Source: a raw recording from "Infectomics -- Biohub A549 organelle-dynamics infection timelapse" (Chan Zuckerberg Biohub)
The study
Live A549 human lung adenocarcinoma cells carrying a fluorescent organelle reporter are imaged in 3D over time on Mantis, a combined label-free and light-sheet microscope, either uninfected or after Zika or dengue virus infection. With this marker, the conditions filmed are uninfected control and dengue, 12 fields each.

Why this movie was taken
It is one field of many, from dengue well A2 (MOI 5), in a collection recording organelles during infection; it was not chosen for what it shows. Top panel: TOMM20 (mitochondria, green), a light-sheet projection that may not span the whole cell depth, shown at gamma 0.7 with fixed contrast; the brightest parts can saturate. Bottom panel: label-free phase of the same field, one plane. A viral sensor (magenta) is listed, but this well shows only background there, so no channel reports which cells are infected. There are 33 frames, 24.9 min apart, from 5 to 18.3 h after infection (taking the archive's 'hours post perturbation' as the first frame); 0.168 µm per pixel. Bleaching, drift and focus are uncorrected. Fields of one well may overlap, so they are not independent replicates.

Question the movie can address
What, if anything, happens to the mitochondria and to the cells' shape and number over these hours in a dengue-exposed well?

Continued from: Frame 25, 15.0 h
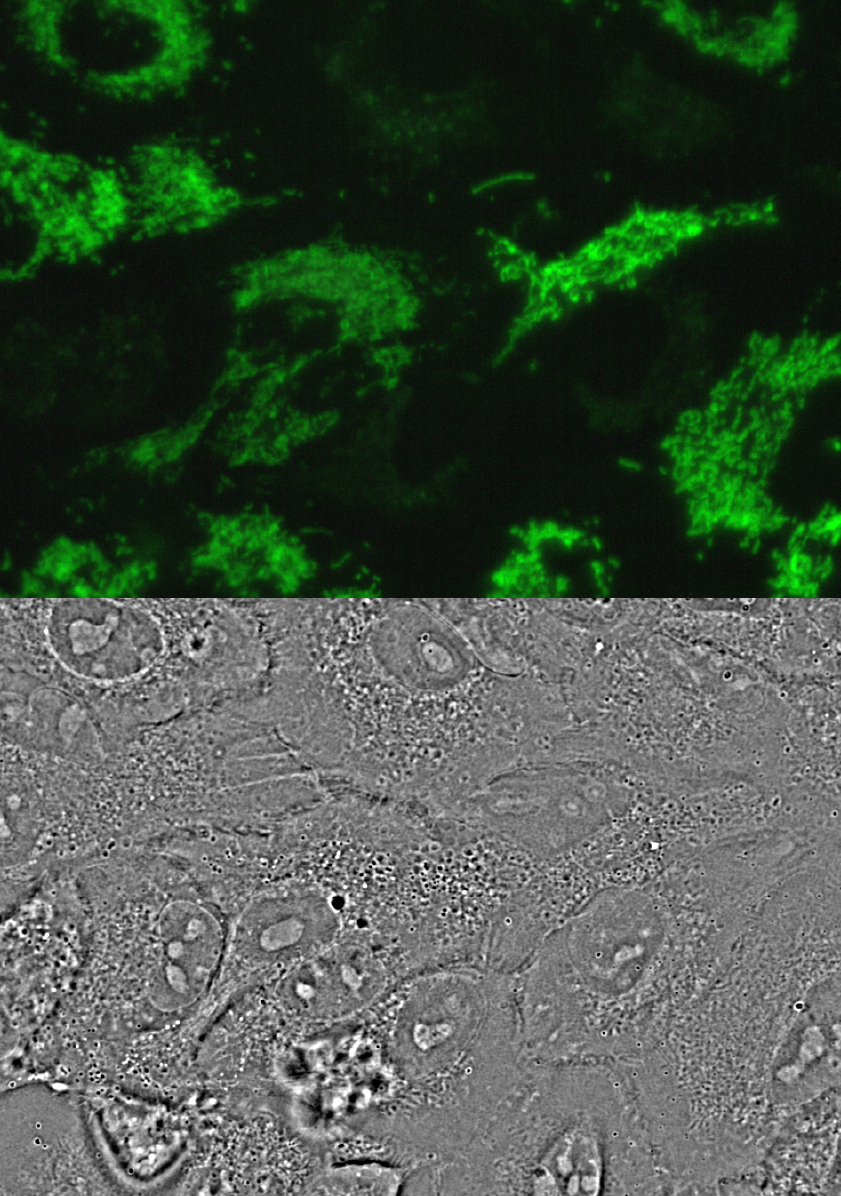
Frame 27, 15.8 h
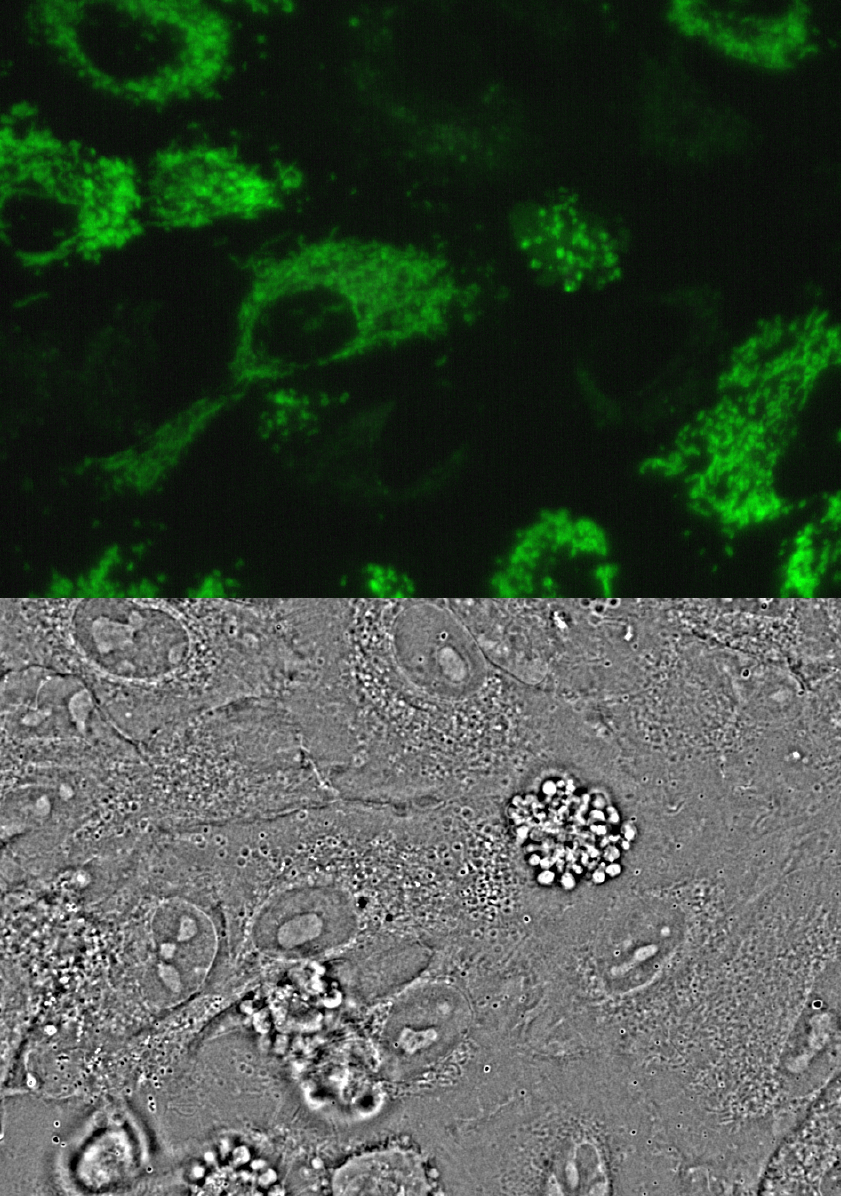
Cell death accelerates: three more cells die, probably by apoptosis, bringing the total to five. The brightest cell was still flat, with nucleoli and a connected network, at 15.0 h. By 15.4 h it is a ball of blebs, and its mitochondria are separate puncta that scatter through a hazy body by 15.8 h. Its collapse within 25 min suggests a late, switch-like step. In other apoptotic cells, BAX and Drp1 together mediate outer-membrane permeabilisation and fragmentation (PMC9016351), so fragmentation here probably belongs to dying. The earlier outward spread was therefore not a lasting recovery.

The cell beside the first corpse loses its clear nucleus by 15.4 h and blebs by 15.8 h as its network shrinks to puncta. A bottom-edge cell blebs by 15.8 h, having kept a dense network at 15.4 h.

Not every contracting cell dies. Next to that bottom-edge corpse, another cell rounds on retraction fibres at 15.4 h and is already spreading by 15.8 h, as in mitosis or transient contraction. The bottom-edge cell with the narrowed nucleus blurs into TOMM20 haze and bright clumps at 15.4 h, yet has its ring of mitochondria back by 15.8 h, so it probably lifted briefly. The central survivor keeps a fine network around an intact nucleus. Clustering in time could reflect dengue or shared stress, including light; this field cannot separate them.

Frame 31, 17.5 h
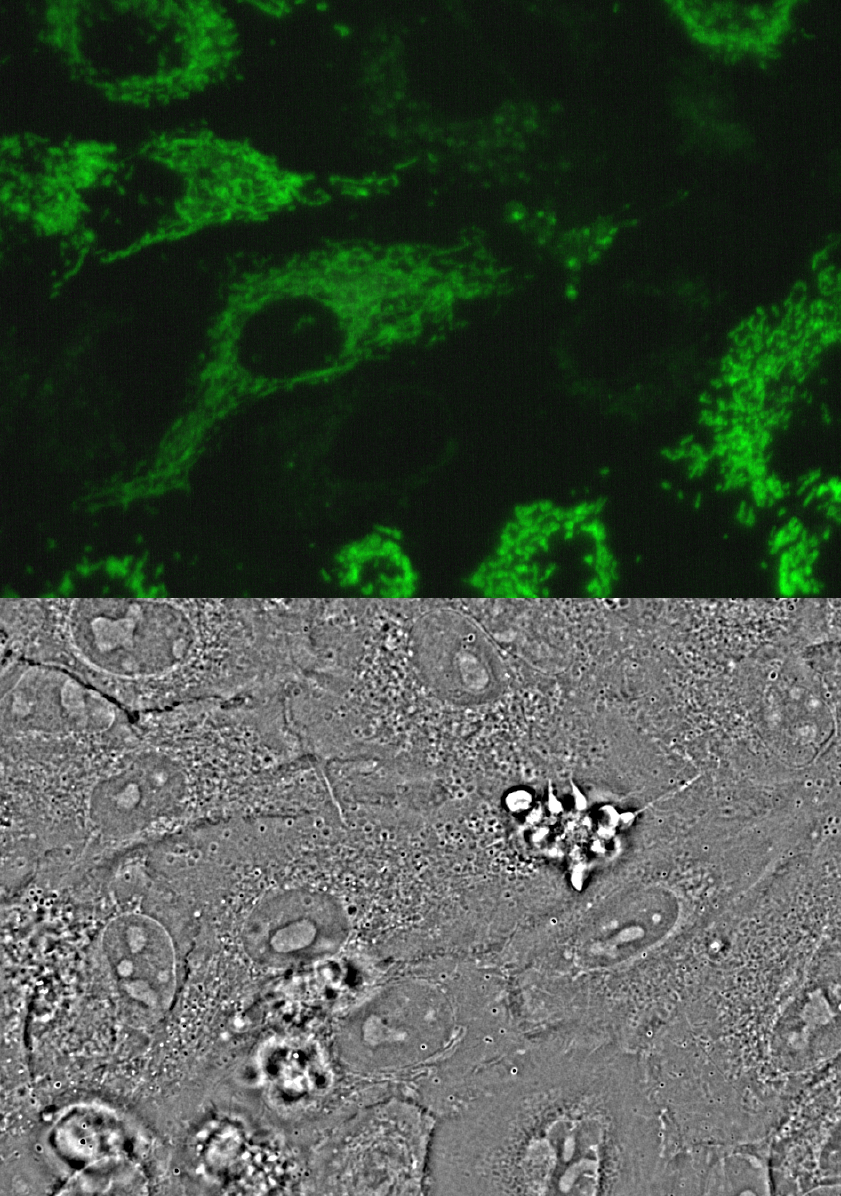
No new cell dies over this interval, so the burst of deaths pauses while the corpses break down. The formerly brightest cell keeps its ball of blebs through 16.2 h, turns irregular by 16.6 h and is a shrunken, spiky cluster by 17.5 h, with a thin fibre to one side. Its scattered TOMM20 puncta and haze thin out to a few clumps. The spikes may be retraction fibres or the membrane protrusions that help other apoptotic cells break into bodies. The dead cell beside the first corpse loses its last puncta from the imaged layer by 16.6 h.

Survivors remain active. The bottom-edge cell that had rounded is flat by 16.2 h, with a speckled interior, and by 17.1 h a ring of mitochondria surrounds its nucleus. This fits mitotic exit, but no sister is visible, so it may only have contracted. At the upper left, a nucleus moves about 15 µm between 15.8 and 17.1 h, more than half of it from 16.2 to 16.6 h, to lie between two mitochondrial masses. By 17.1 h filaments extend ahead of it and a strand trails, consistent with migration. The central survivor fills its narrow neck with mitochondria, joining its process to the perinuclear network. Such intact filaments still argue against layer-wide fragmentation.

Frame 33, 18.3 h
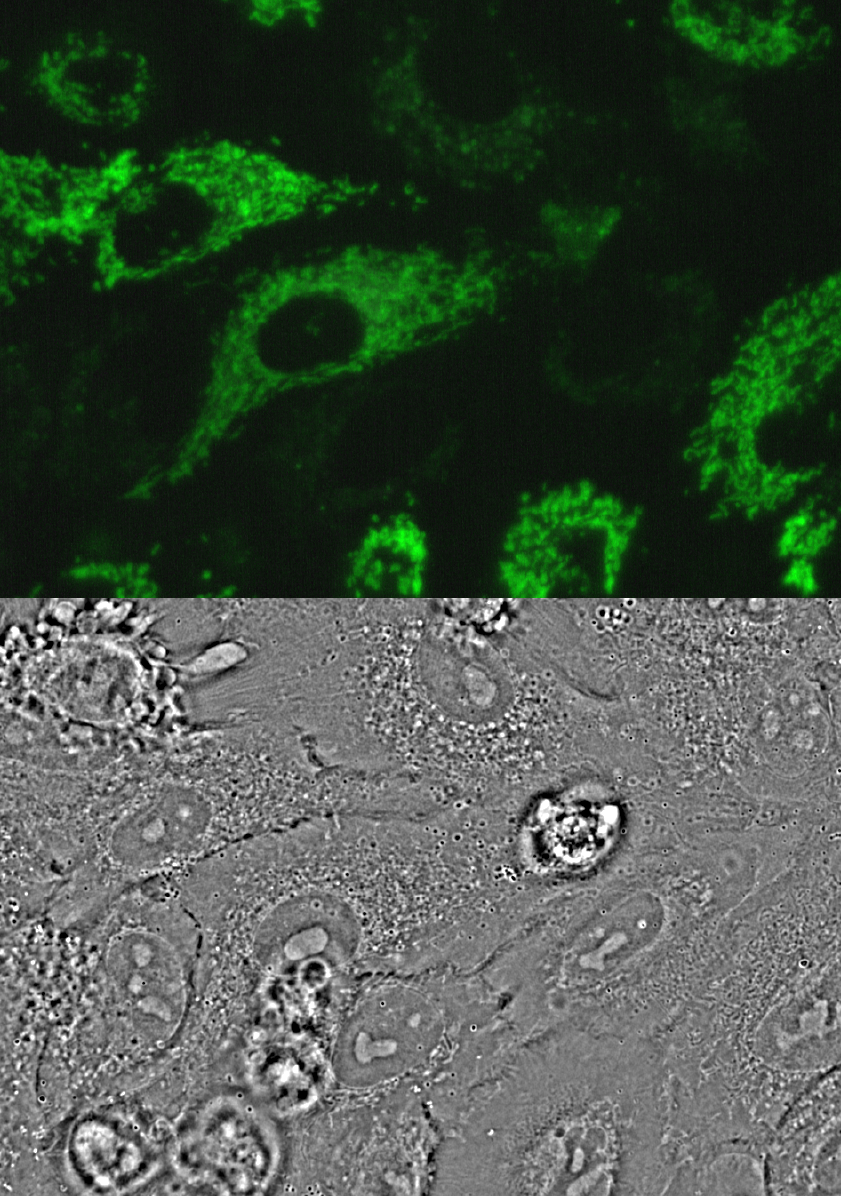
A sixth cell probably begins to die, at the upper left, although the movie ends before its fate is clear. It stays flat, with distinct nucleoli and a broad mitochondrial ring, through 17.9 h. By 18.3 h it has drawn inward on retraction fibres, with bleb-like bodies around its rim, a mottled nucleus and a smaller, sparser TOMM20 ring of short pieces. The blebs favour apoptosis over mitotic rounding. A refractile body also appears at the upper edge, but its identity is uncertain.

Older corpses round up: the spiky remains of the formerly brightest cell and the blebbed bottom-edge cell become smooth-edged by 17.9 h, probably as membranes fail and they swell (secondary necrosis). In the former, TOMM20 puncta blur into haze.

The migrating survivor closes its mitochondria around its nucleus, while the central survivor's mitochondria withdraw from the tip of its process. By the end, early divisions have given way to scattered deaths without layer-wide fragmentation; dengue remains one possible cause.

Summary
TOMM20 labels the mitochondrial outer membrane, outlining networks that fission, fusion and microtubule transport reshape as cells divide, migrate and die. From 5 to 8.7 h the layer proliferates: two cells divide by 6.7 h, and a third, rounded from 7.1 h, has probably completed mitosis by 8.7 h. From 8.7 to 11.7 h the brightest cell draws its mitochondria into a juxtanuclear mass, probably by inward transport, roughly halving their spread, while most neighbours keep extended networks.

Deaths, probably apoptotic, then appear: two cells by 13.3 h, the first being the small central cell whose mitochondrial strand had just parted, and three more by 15.8 h. The brightest cell spreads its mitochondria again by 15.0 h, but by 15.4 h it is a ball of blebs with punctate TOMM20. A sixth cell is probably dying at 18.3 h, when older corpses have become smooth-edged, as in secondary necrosis. Survivors still migrate and remodel: the central cell ends with a continuous-looking network around an intact nucleus and along its process.

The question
The movie answers the descriptive question partly and cannot alone assign dengue a role. Mitochondria show no clear layer-wide elongation, fragmentation or loss: the central and right-hand cells keep networks from 5.0 to 18.3 h, although the right-hand cell's pieces may shorten slightly, a trend that varying focus could produce. Clear fragmentation accompanies individual death, as in the brightest cell between 15.0 and 15.8 h. Cells change shape through mitosis (5.0–8.7 h), migration and apoptotic blebbing (12.1–18.3 h). Divisions add cells early; later at least five die and none is seen to divide into two, though a bottom-edge cell rounds and re-spreads at 15.0–16.2 h, possibly in mitosis. Net number is uncertain because cells cross the field's edges.

Two uninfected fields from another well showed dividing cells but no evident blebbed corpses in the frames checked, whereas two further fields of this well and one of another dengue well did. That favours an association with dengue exposure over light or ordinary culture death. It is not proof: infection is unmarked here, the fields of a well are not independent, and in other work infected A549 cells showed increased cleaved caspase-3 only at 48 h (PMC7766445).

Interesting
1. The central survivor's refractile granules fade steadily from about 12.5 to 18.3 h, while granule contrast across the field and in the upper-centre cell does not fall. If they are lipid droplets, it may be consuming them; in other work dengue-induced autophagy depletes lipid-droplet triglycerides (PMC3185800). Confidence is low to moderate: field-wide focus is an unlikely cause, but local focus or redistribution remains possible. Lipid-droplet and lysosome dyes, with infection staining and full z-stacks, would test this.

2. Death may favour reporter-bright cells: all six had clear TOMM20 signal, while the dividing dim cells' daughters show no clear death. High TOMM20 expression could sensitise cells to stress or light. Confidence is low, because several bright cells, including the right-hand one, survive, and bright cells in the uninfected fields checked did not visibly die. Scoring death against initial intensity, infection and light dose across wells would test it.

3. Mitochondria rearrange before two of the deaths: the brightest cell gathers and re-spreads them, and the small central cell's strand parts less than an hour before it blebs. This could mark early stress or ordinary remodelling. The sequences are clear, but their link to death is weak. Membrane-potential and caspase reporters, compared across many dying and surviving cells with dynein inhibition, could test it.

